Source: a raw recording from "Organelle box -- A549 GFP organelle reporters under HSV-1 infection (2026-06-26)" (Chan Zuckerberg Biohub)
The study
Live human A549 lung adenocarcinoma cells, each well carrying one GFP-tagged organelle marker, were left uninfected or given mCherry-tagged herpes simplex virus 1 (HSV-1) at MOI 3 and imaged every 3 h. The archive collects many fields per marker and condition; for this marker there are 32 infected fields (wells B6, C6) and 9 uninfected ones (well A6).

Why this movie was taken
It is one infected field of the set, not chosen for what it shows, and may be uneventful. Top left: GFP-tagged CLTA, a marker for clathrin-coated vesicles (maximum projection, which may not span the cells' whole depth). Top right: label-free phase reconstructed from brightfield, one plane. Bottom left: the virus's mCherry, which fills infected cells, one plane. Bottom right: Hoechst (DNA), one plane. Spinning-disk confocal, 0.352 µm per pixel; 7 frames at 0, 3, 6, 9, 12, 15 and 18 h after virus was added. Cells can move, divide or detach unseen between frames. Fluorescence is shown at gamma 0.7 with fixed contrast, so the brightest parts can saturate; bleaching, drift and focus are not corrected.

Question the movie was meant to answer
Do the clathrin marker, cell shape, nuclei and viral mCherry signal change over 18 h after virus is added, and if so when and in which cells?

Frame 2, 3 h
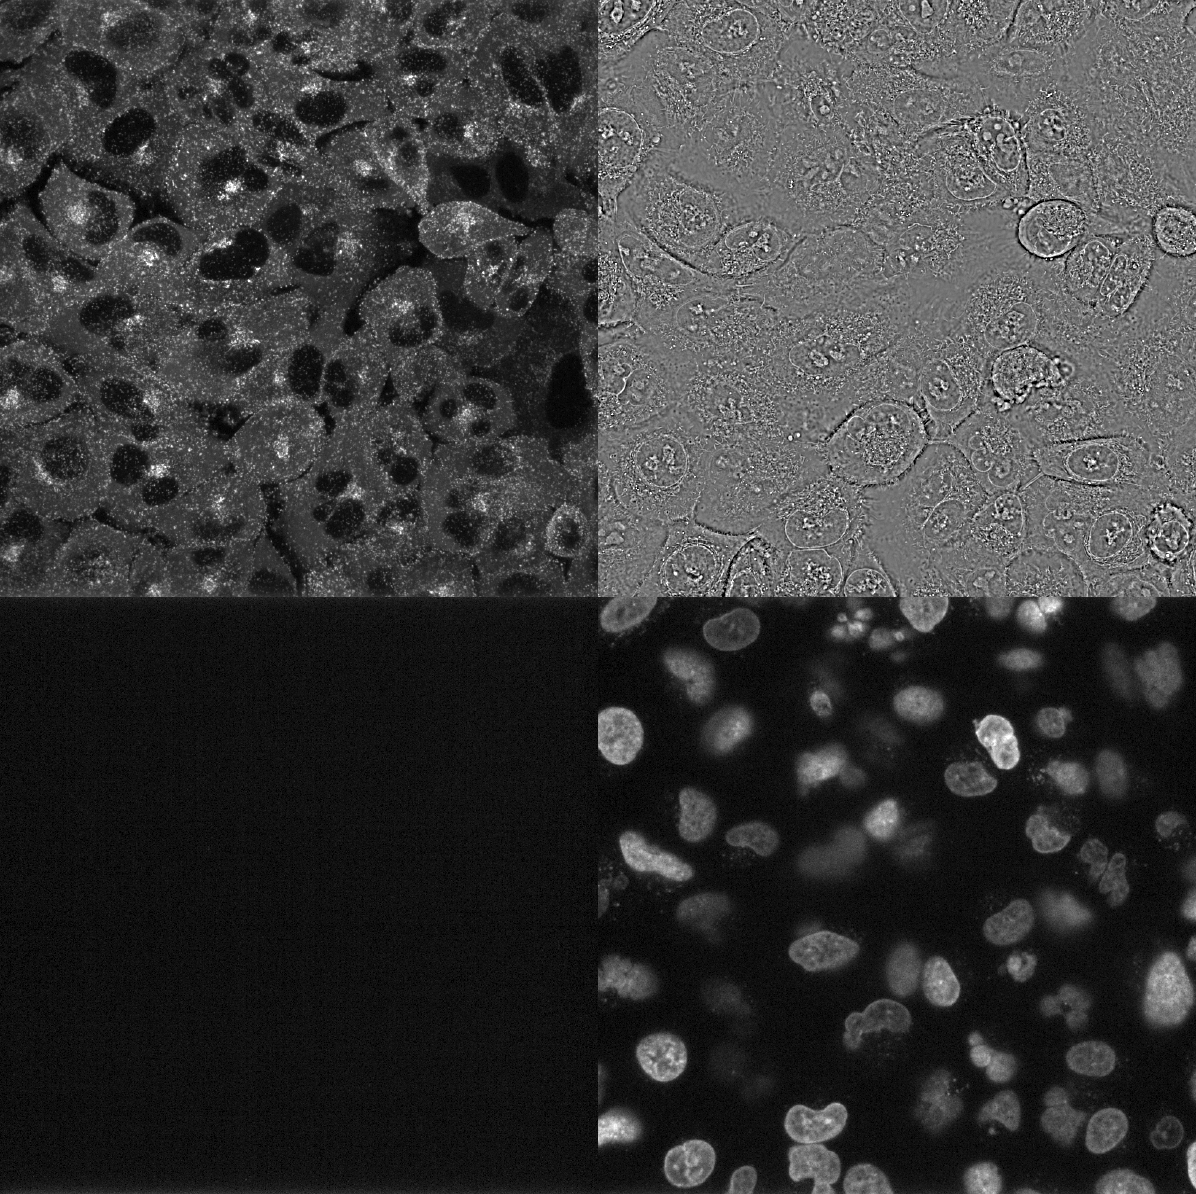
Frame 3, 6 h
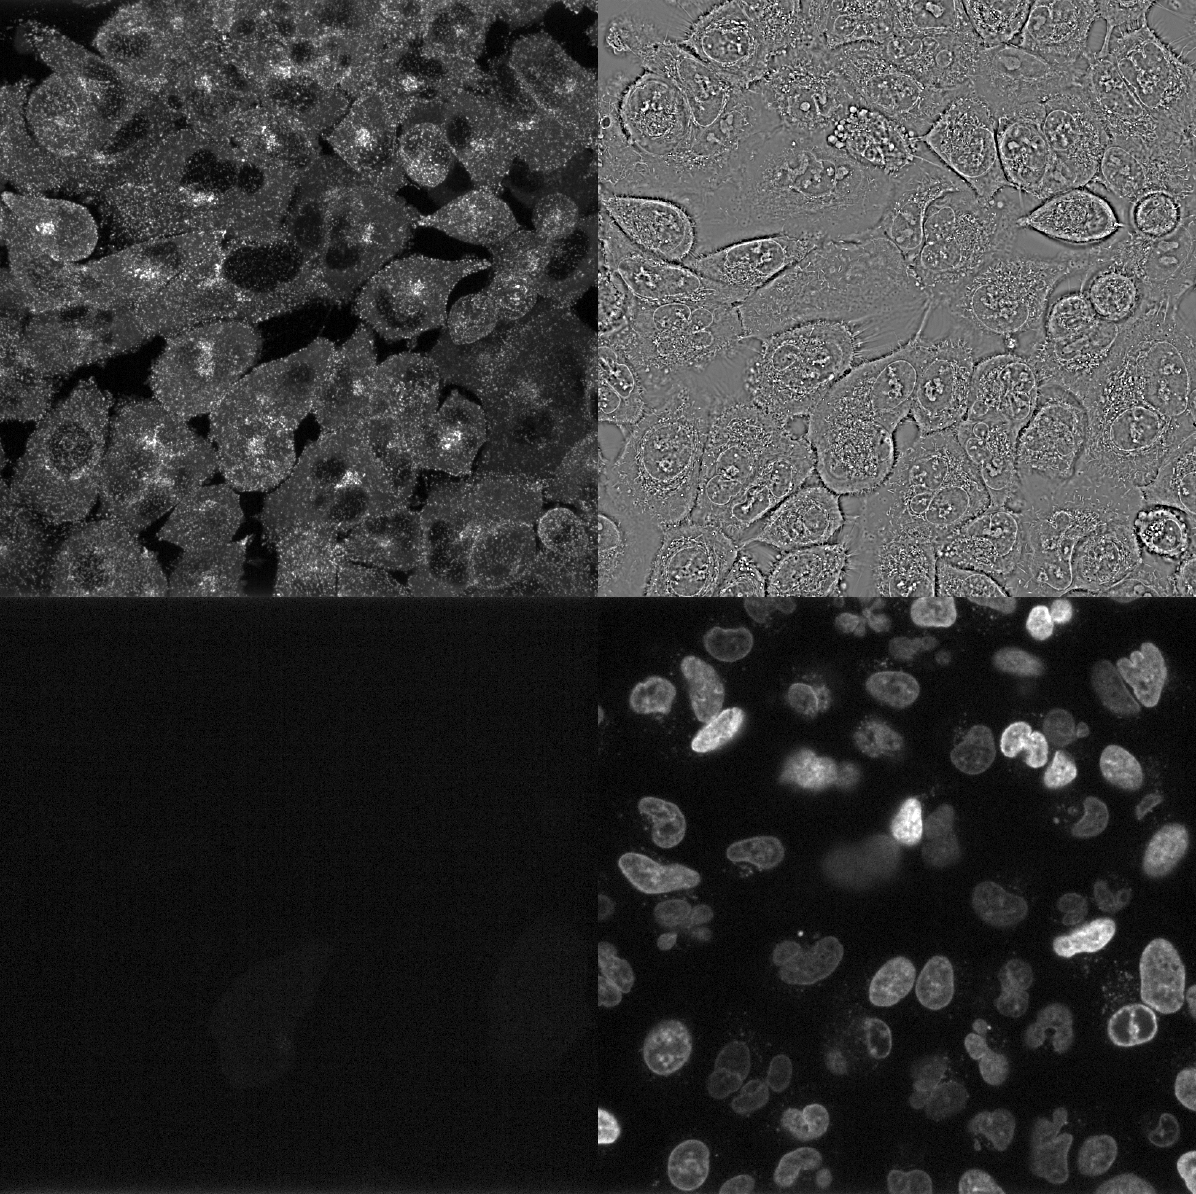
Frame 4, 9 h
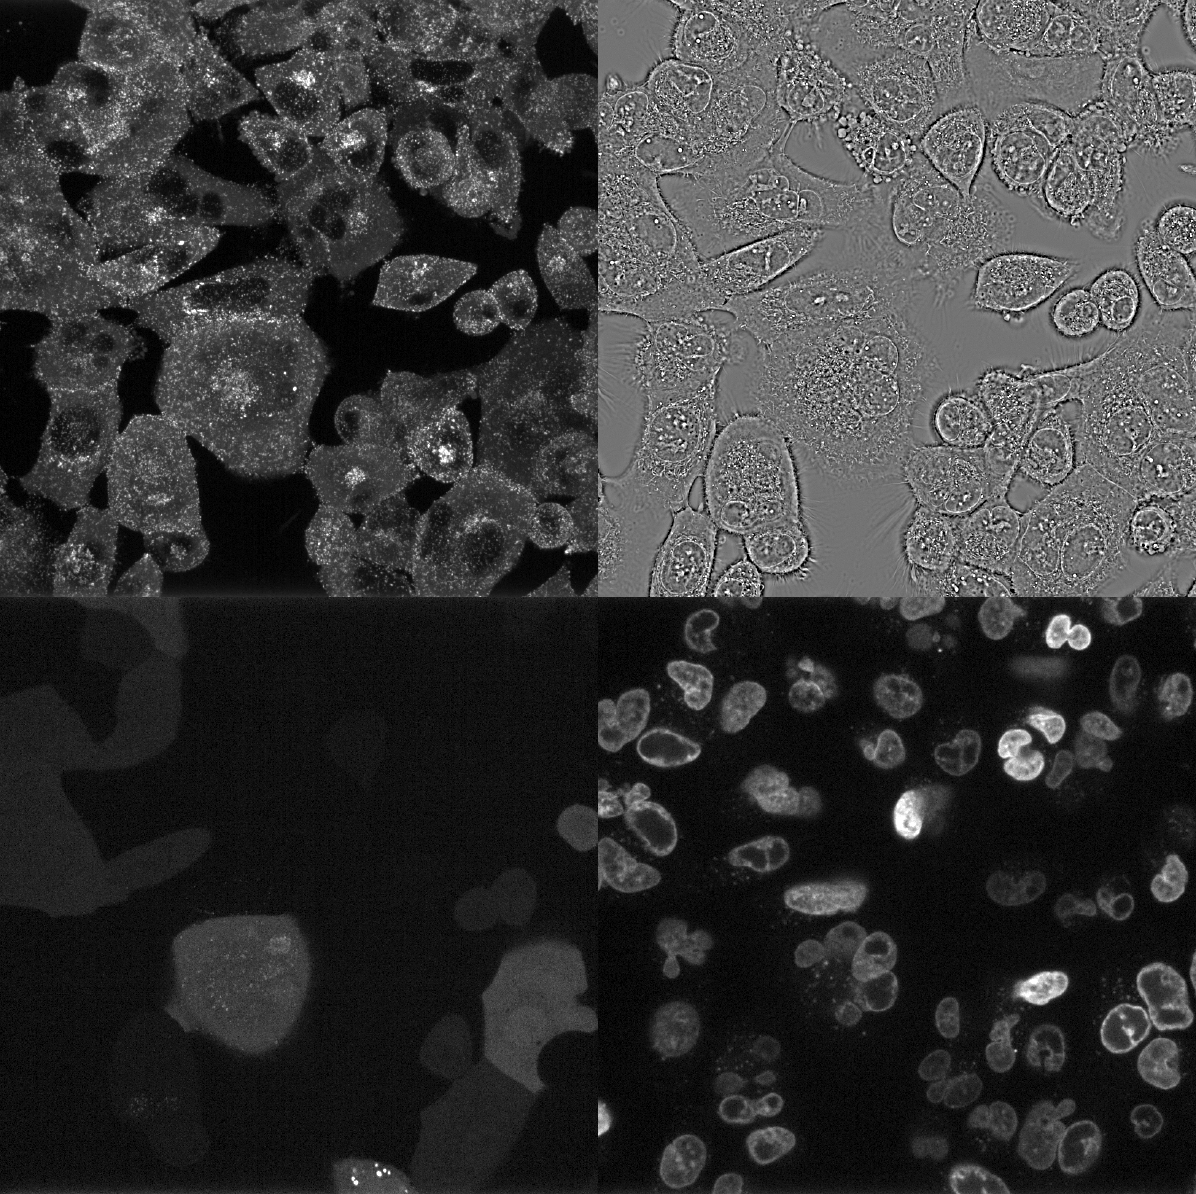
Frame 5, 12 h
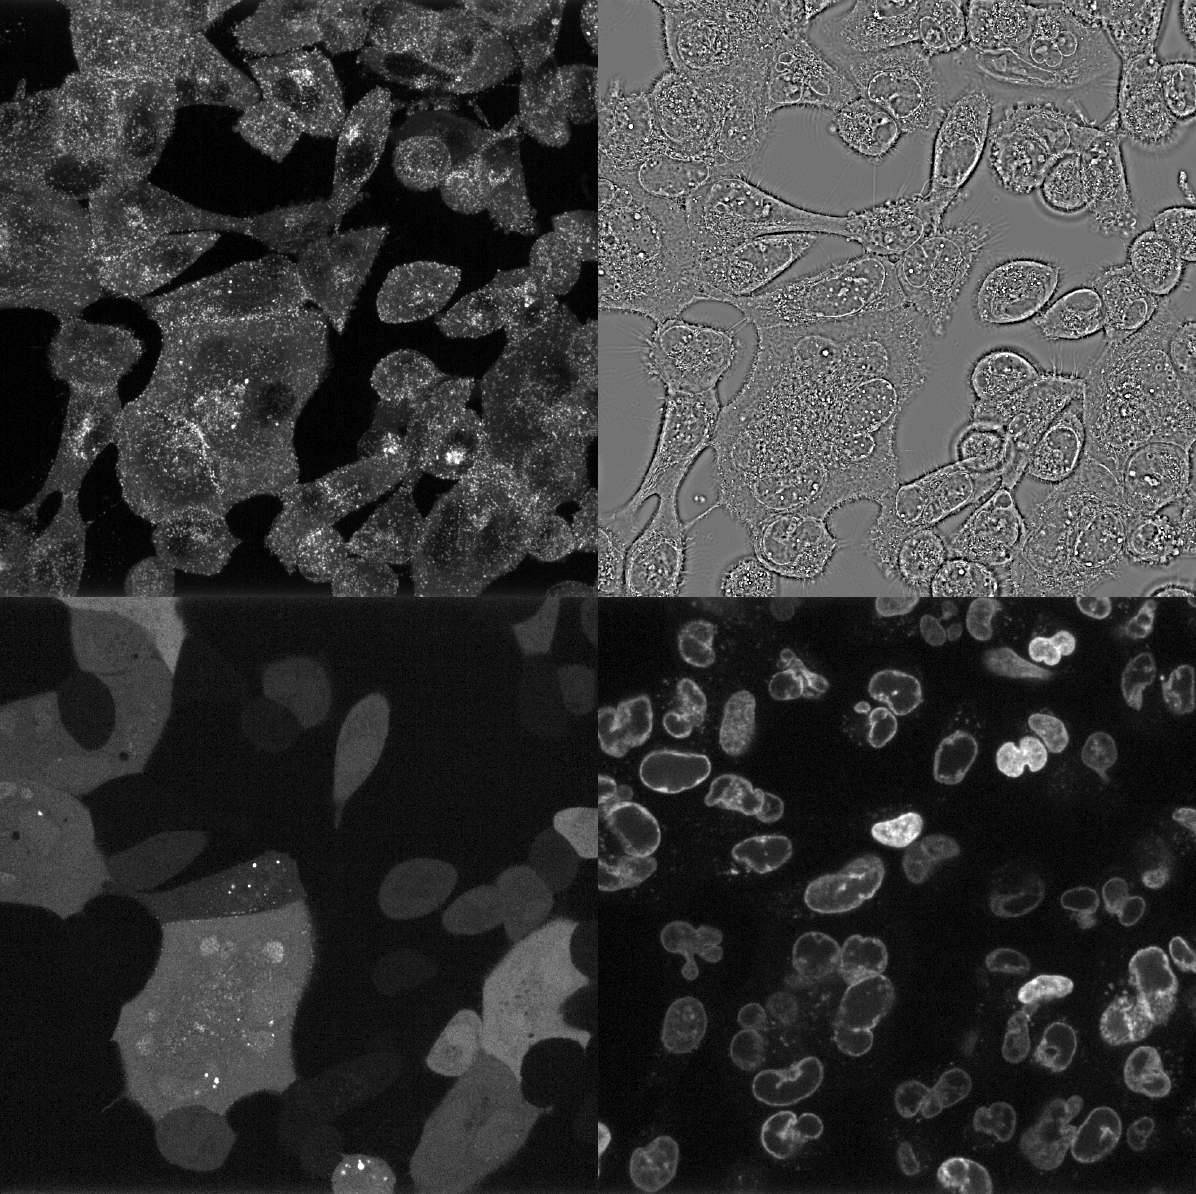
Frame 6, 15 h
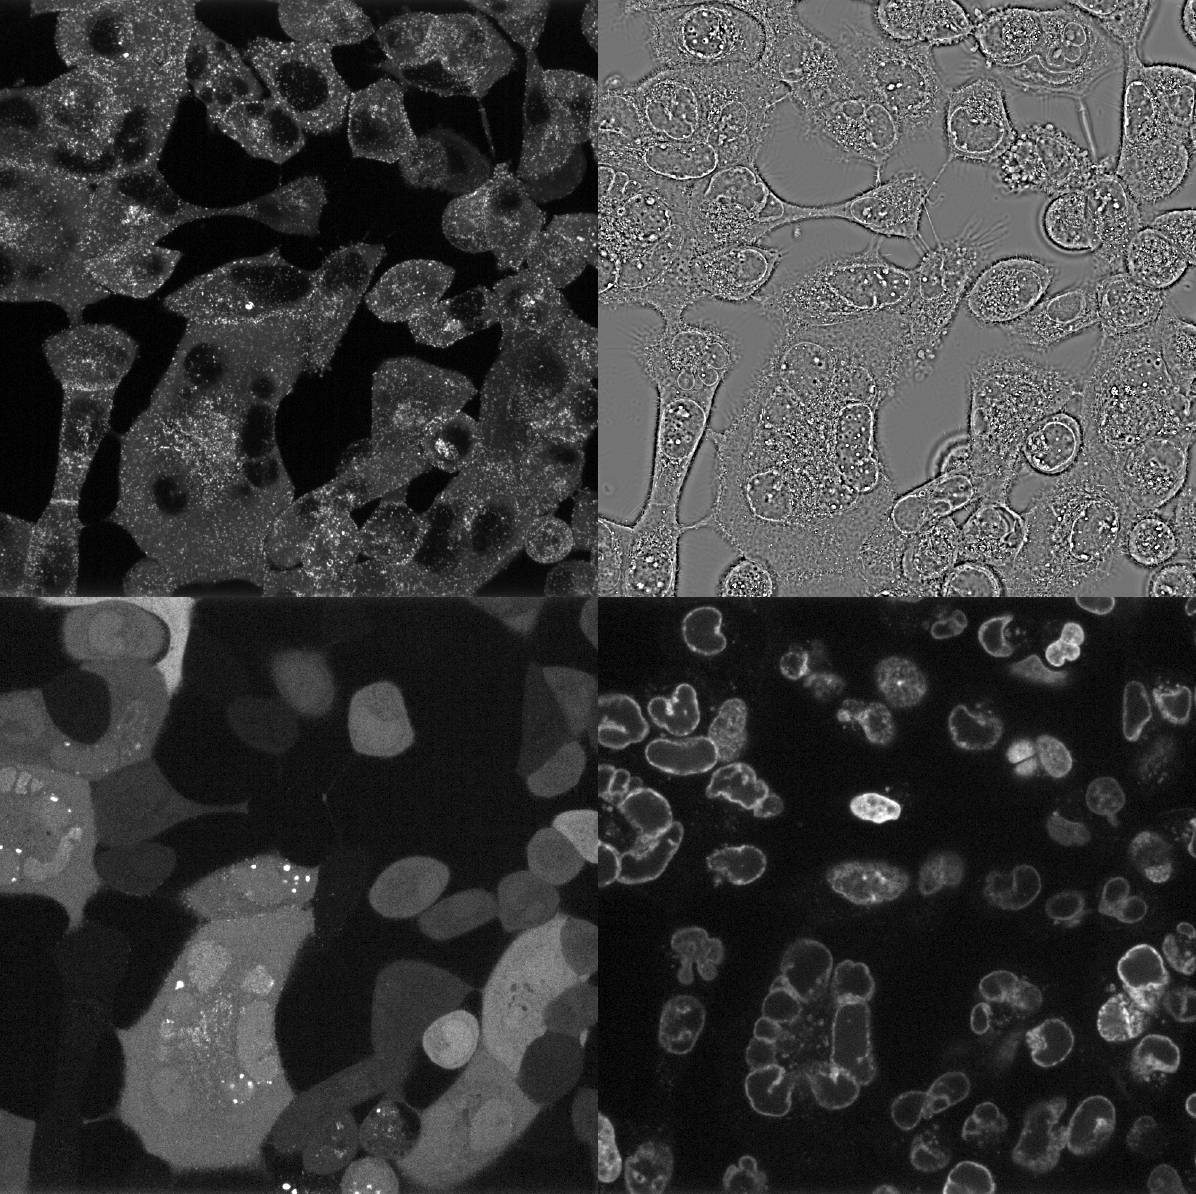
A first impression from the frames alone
Stepwise growth of one syncytium while most touching infected cells stay unfused. Seen: two cells at 6 h give way to one cell with about five nuclei at 9 h. By 12 h its even mCherry covers the dimmer neighbour and the labelled area has about doubled; by 15 h a further cell is no longer separate. Most other touching positive cells keep distinct mCherry levels. Known: extensive fusion is typical of syn variants (for example in gB or gK), whereas wild-type HSV-1 usually causes little. Inference: a rare syncytial variant, a cell with unusual glycoprotein or receptor levels, or chance could make one cell fusogenic. The start between 6 and 9 h would be rather early for fusion by newly made glycoproteins.

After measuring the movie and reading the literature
Some herpes-infected lung cells fuse, most do not
In herpes-infected lung cells, one early-glowing cell merges in steps with two neighbours into a giant cell with many nuclei while another touching neighbour stays separate, and cells also merge in two of three other infected fields examined.

Tests that could not be run come first: no membrane marker, photobleaching, fusion-null virus or stock sequence is available, and uninfected cells carry no mCherry. The cause is therefore inferred.

The central giant cell is a real syncytium. At 6 h its mCherry outlines one continuous cell with two or three nuclear profiles, so the first reader's 'two cells' is not certain. By 9 h it holds about five or six profiles, a count inflated by the lobed nuclei that uninfected A549 cells also have. From 9 to 12 h its area doubles and a neighbour nine times dimmer becomes indistinguishable from it, 192 against 184. By 15 h the round cell below is taken in and about nine or ten nuclear outlines form a ring.

Two measurements urge caution. In C6_5 two touching cells match at 12 h but are sharply different at 15 h, so even mCherry once is not proof. And at 12 h a clathrin-rich band still marks the old interface. Fusion is secure by 15 h and likely at 12 h.

Two other fields give better evidence of mixing. In C6_5 a bright cell (135-189) touches a dimmer multinucleate one (73-87) at 15 h; at 18 h they are one body at about 98-113. In C6_13 a dim cell (41-44) between two bright cells becomes continuous with both at 193-255. In all, five contacts are lost in three of four infected fields; B6_11 shows none clearly. By contrast 16 contacts followed by eye stay sharp from 15 to 18 h, a tally that favours visible edges. The upper neighbour of the main syncytium is also never mixed.

So fusion is selective, but not unique to one cell. A single syncytial mutant is unlikely; a mixed or weakly fusogenic stock remains possible, and the record does not name the strain. Largest nuclear clumps at 18 h are 841-1,480 µm² in infected and 420-538 in two uninfected fields, suggestive only, because infected nuclei swell and crowd. The GFP projection could misplace the clathrin band in height; it could not dilute single-plane mCherry.

The result is ordinary biology. Natural HSV-1 strains range from strongly syncytial to slightly fusogenic (PMC10675736), and a gB variant shows 20% fusion at 12 h (PMC5962101). New is only the live, stepwise view in A549 cells. What decides which contacts fuse is unanswered.

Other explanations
1. A rare syncytial variant (gB, gK, UL20, UL24) in one cell, about 0.1 as sole cause. For: strong local fusion beside unfused contacts. Against: fusion also at two sites in well C6. A mixed or weakly syncytial stock is not excluded and needs sequencing.
2. Overlapping or equally bright unfused cells, about 0.03 for the whole event but about 0.25 for the 12 h step. For: a coincidental match occurs in C6_5 at 12 h, and the CLTA band persists at 12 h. Against: evenness persists, the band disappears and nuclei share a ring by 15 h.
3. Pre-existing lobed or multinucleate A549 cells, or failed division, about 0.03. For: multilobed nuclei in an uninfected field and near the site at 6 h. Against: separate neighbours disappear and dye levels mix. Largest nuclear clumps at 18 h are 841-1,480 µm² in four infected and 420-538 in two uninfected fields, but swelling and crowding of infected nuclei, and ring filling, add to this.
4. Unusual receptor or glycoprotein level in the hub: not testable. The hub is among the earliest mCherry-positive cells, but in C6_5 the large multinucleate cell is the dimmer partner, which goes against a simple 'brightest cell is the hub' rule.

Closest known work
Nearest: PMC10675736 (opened). Two natural HSV-1 strains: HB94 forms obvious syncytia with nuclei gathered together; HN19 shows 'only a small portion of membrane fusion'. Same: fusion that can be extensive or slight, with gathered nuclei. Differs: the syncytium assay described is in Vero at MOI 0.01, fixed at 24 h with ZO-1.
PMC5962101 (opened): wild-type HSV-1 in Vero forms syncytia with salubrinal, a gBsyn variant gives 20% fusion at 12 h at MOI 1, gKsyn-infected cells prefer infected partners, UL20syn and UL24syn are weakly fusogenic. Same: fusion by 12 h and among infected cells. Differs: Vero and BHK21, end-point assays in the passages read.
PMC12499918 (opened): syncytial gK, gB and gD variants arise when a hypermutator HSV-1 is passaged in Vero; makes a mixed stock plausible.
PMC13556964 (opened): review of syncytium-forming HSV-1.
PMC5676043 and PMC10374626 (not opened; abstracts): single-cell heterogeneity of HSV-1 infection; the openings shown do not mention fusion.
Left as new: only the live, stepwise view with mixing of viral mCherry in A549 cells, not found in the papers read.

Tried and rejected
Conservation of total mCherry failed as a fusion test: the signal rises 3.5-fold from 9 to 12 h through synthesis. Even mCherry alone was rejected as proof (C6_5 coincidence). CLTA band as a sign of imminent fusion: rejected, also at unfused contacts. Mis-placed samples: the C6_5 15 h patch at (360,190) reading 13 and the 18 h 'left' patch reading 54 in a check (a different small cell, as a check shows) are not used; the upper-contact line in a check lay about 12 px off the edge, so its 0.84 ratio understates the step. Call-12 masks at 15 and 18 h include the upper neighbour. Automatic plateaus also split nuclei, so their contact ratios (median 2.3-3.9) are only indicative. Nuclear clump size is confounded by swelling and crowding. Could projection or excerpting create it? GFP is a maximum projection, so the 12 h CLTA band may lie at another height than the mCherry plane. mCherry and Hoechst are single planes, so they do not sum overlapping cells, though optical blur can; a tilted edge could shift a border but not dilute a bright cell. No frame averaging was used; median filters (up to 9 px) are far smaller than cells. Only 4 of 32 infected and 2 of 9 uninfected fields were seen.

